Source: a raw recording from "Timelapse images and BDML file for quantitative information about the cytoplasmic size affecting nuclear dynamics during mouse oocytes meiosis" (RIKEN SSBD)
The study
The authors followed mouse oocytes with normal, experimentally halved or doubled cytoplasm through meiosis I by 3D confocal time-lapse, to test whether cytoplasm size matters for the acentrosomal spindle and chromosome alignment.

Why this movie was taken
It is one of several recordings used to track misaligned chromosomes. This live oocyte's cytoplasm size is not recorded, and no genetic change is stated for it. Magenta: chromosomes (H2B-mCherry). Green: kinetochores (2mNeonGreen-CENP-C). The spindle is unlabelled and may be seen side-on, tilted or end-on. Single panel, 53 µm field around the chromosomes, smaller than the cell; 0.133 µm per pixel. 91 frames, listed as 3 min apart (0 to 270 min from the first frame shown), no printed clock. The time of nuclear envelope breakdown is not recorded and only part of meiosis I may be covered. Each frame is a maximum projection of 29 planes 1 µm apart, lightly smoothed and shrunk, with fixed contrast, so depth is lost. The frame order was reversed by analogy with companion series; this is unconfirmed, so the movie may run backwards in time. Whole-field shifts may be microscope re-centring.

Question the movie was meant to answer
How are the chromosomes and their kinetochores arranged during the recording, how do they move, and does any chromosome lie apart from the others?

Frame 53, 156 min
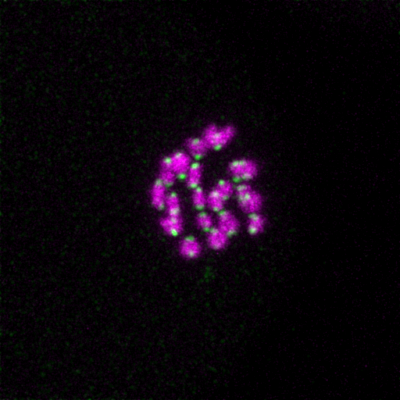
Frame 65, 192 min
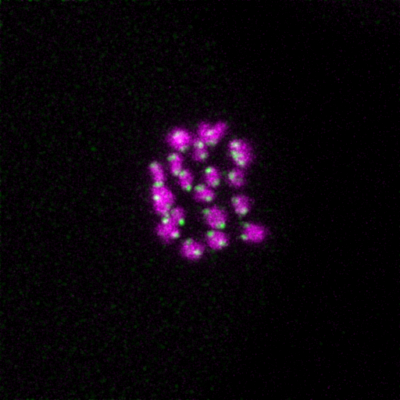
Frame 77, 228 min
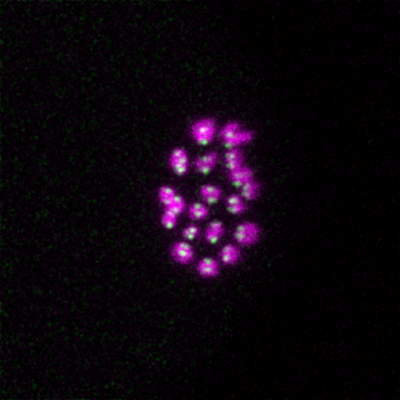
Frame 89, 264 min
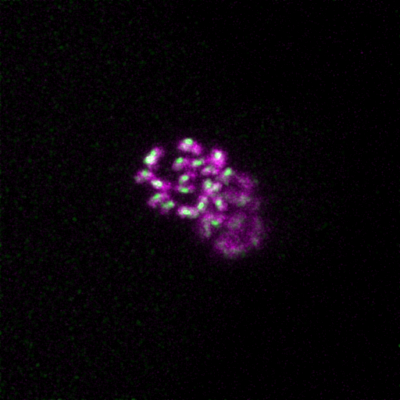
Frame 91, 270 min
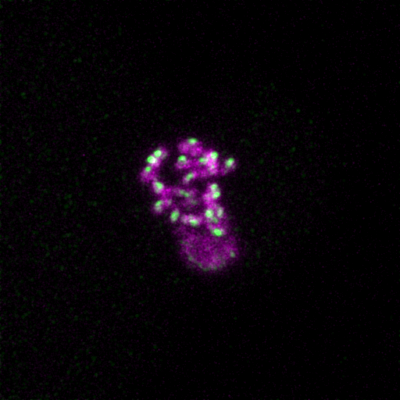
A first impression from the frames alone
The plate is longest along the projected homolog axis, which a tilted round disc should not be. Seen: at 153-156 min the set measures very roughly 17-18 µm along the direction of stretched bivalents and about 15 µm across. At 246 min it is about 20 by 13 µm, and the CENP-C pairs I can read still run roughly along the long direction. Established geometry: a flat circular plate perpendicular to the spindle axis is foreshortened along the projected axis, so that direction should be the short one. Inference: the plate is elliptical, or bivalents remain spread along the spindle axis until shortly before they split. My repeated explanation by tilt of a disc does not account for this.

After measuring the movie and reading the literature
One egg's chromosome plate looks oval before splitting
In one filmed mouse egg, the flattened image shows the chromosomes in an oval rather than round group just before they separate, and simple tilting of a round plate does not readily explain it.

The test this claim needs most, a 3D fit, could not be run. What follows rests on flattened images of one oocyte.

Just before the homologs separate, the bivalents form an oval: the DNA outline is 21.5 by 13.3 um at 243 min, and the centroid ratio is 1.53-1.70 in all nine frames 76-84. In 5 of 5 sampled late frames the long side lies within 30 deg of the kinetochore-pair axis; earlier, in frames 50-74, in 8 of 13. The claim for 153-156 min is weak, since the centroids were almost round, and at 105-129 min the pairs lay across the long side.

The pair axis is not a product of crowding. Randomly turning the spots within each blob gives R of at most about 0.18, against 0.57 observed, and autocorrelation agrees. DNA-blob shape does not agree: most late blobs are stretched across the plate, perhaps because arms dominate near end-on.

The reader's geometry needs correcting. The pairs are short, so the spindle is probably seen within about 25-30 deg of end-on (inference), and tilt would shorten a disc only slightly. The question is why an almost face-on plate is not round. Spaced round discs gave a comparable shape in 0 of 1500 simulated draws at each of these tilts.

Two results weaken this. Removing the two topmost bivalents lowers the ratio to 1.29-1.46, which overlaps the upper range for a round disc. And spots dim towards the right, as if that side were deeper. A sheet tilted that way, and oblique to its own bivalents, could give the oval by projection. Against it, the pairs have little sideways extent, and the right side is also beside the cell edge. I therefore put a truly oval plate at about 55%. Spreading along the spindle axis needs improbably large distances.

The cause is untested. The plate lies beside the projected cell edge and parallel to it late on, but it was as close when nearly round.

No companion movie offers the same view, so repetition is untested. Parallel orientation was absent in late L6 (0 of 23 frames) and L29 (0 of 10), and present in 43% of 35 late L1 frames, including a late prometaphase stretch.

The record does not mention plate shape and the source paper was not available. The nearest paper opened, on mouse meiosis II plates, treats the spindle as a rotated outline. What may be new is an oval meiosis I plate in one oocyte, pending 3D data.

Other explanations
(1) Sheet tilted about the vertical and oblique to its own bivalents (about 0.2). For: CENP-C spots dim to the right, log-slope -0.05 to -0.08 per um in frames 72-84 against -0.02 in frames 20-29, DNA also dimmer. Against: narrowing from 18.5 to 10.5 um needs about 55 deg, which should part homologs sideways by about 2.7 um; observed median |dx| is 0.53 um, |dy| 1.46 um. The DNA gradient is similar from frame 20 on, and the right side is next to the cell edge, where optics may dim it. Within-pair brightness gave no depth sign (-0.075, CI -0.25 to 0.05).
(2) A nearly round plate plus two outlying bivalents at the top (about 0.1). For: a check. Against: the rest remains above 1.29 with its long axis at 73-104 deg.
(3) Bivalents spread along the spindle axis, the reader's other option (about 0.08). Needs an axial SD near 10 um at 26 deg tilt, or 6.6 um at 47 deg (arithmetic from a check SDs); side-on L1 plates are about 6-10 um across.
(4) Paired dots are sister kinetochores (about 0.07). Some blobs show 3-4 dots. The oval would stay; its relation to the homolog axis would not.
(5) Segmentation or drift: unlikely; outline, centroids and spot covariance agree.

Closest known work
Nearest opened: PMC11423871 (passages). Mouse MII spindles within about 30 deg of the optical axis, 3D-resliced plates with an outer chromosome ring; spindle shape treated as a rotated outline. Same: near-end-on oocyte plate. Differs: MII, no change over time; its ellipses in the passages read are single chromosomes. Left as possibly new: a non-round MI plate whose ratio rises until anaphase, in one oocyte, unproven in 3D.
PMC12457643 (passages): mouse MI belt and plate, inner/outer bivalent stretching; no oval plate in passages read.
PMC12475937 (abstract only): C. elegans cortical spindles shorter and narrower than central ones; loose parallel.
PMC12800424 (passages): used for the citation only.

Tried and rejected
Projection: depth is lost, so a tilted, sheared or curved sheet could produce the oval. Cropping in z is unlikely to have removed many bivalents, since 18-21 blobs were found in frames 76-84. Averaging is not the cause: the shape is in single frames. In-plane smoothing is the same in both directions and small beside the plate.
Nearest-neighbour CENP-C pairing was noisy: frame 84 R 0.32, frames 72 and 74 not significant. Single-frame in-blob axis not significant at frames 72, 74, 78. DNA-blob elongation disagreed: 66-86 deg from the plate long axis at frames 72-82 and 39 deg at 84, with R up to 0.76 at frame 78; it counts against the pair axis unless, as I think, bivalent arms or neighbours dominate blob shape near end-on, which is untested.
Autocorrelation control: peak in L6, none clear in L29. Anaphase frames 85-87: no consistent split vector; pair axes 26 and 16 deg at frames 85-86 were not significant. Brightness as depth: uncalibrated; first attempts failed, rerun; bins in a check are contaminated by noise spots.

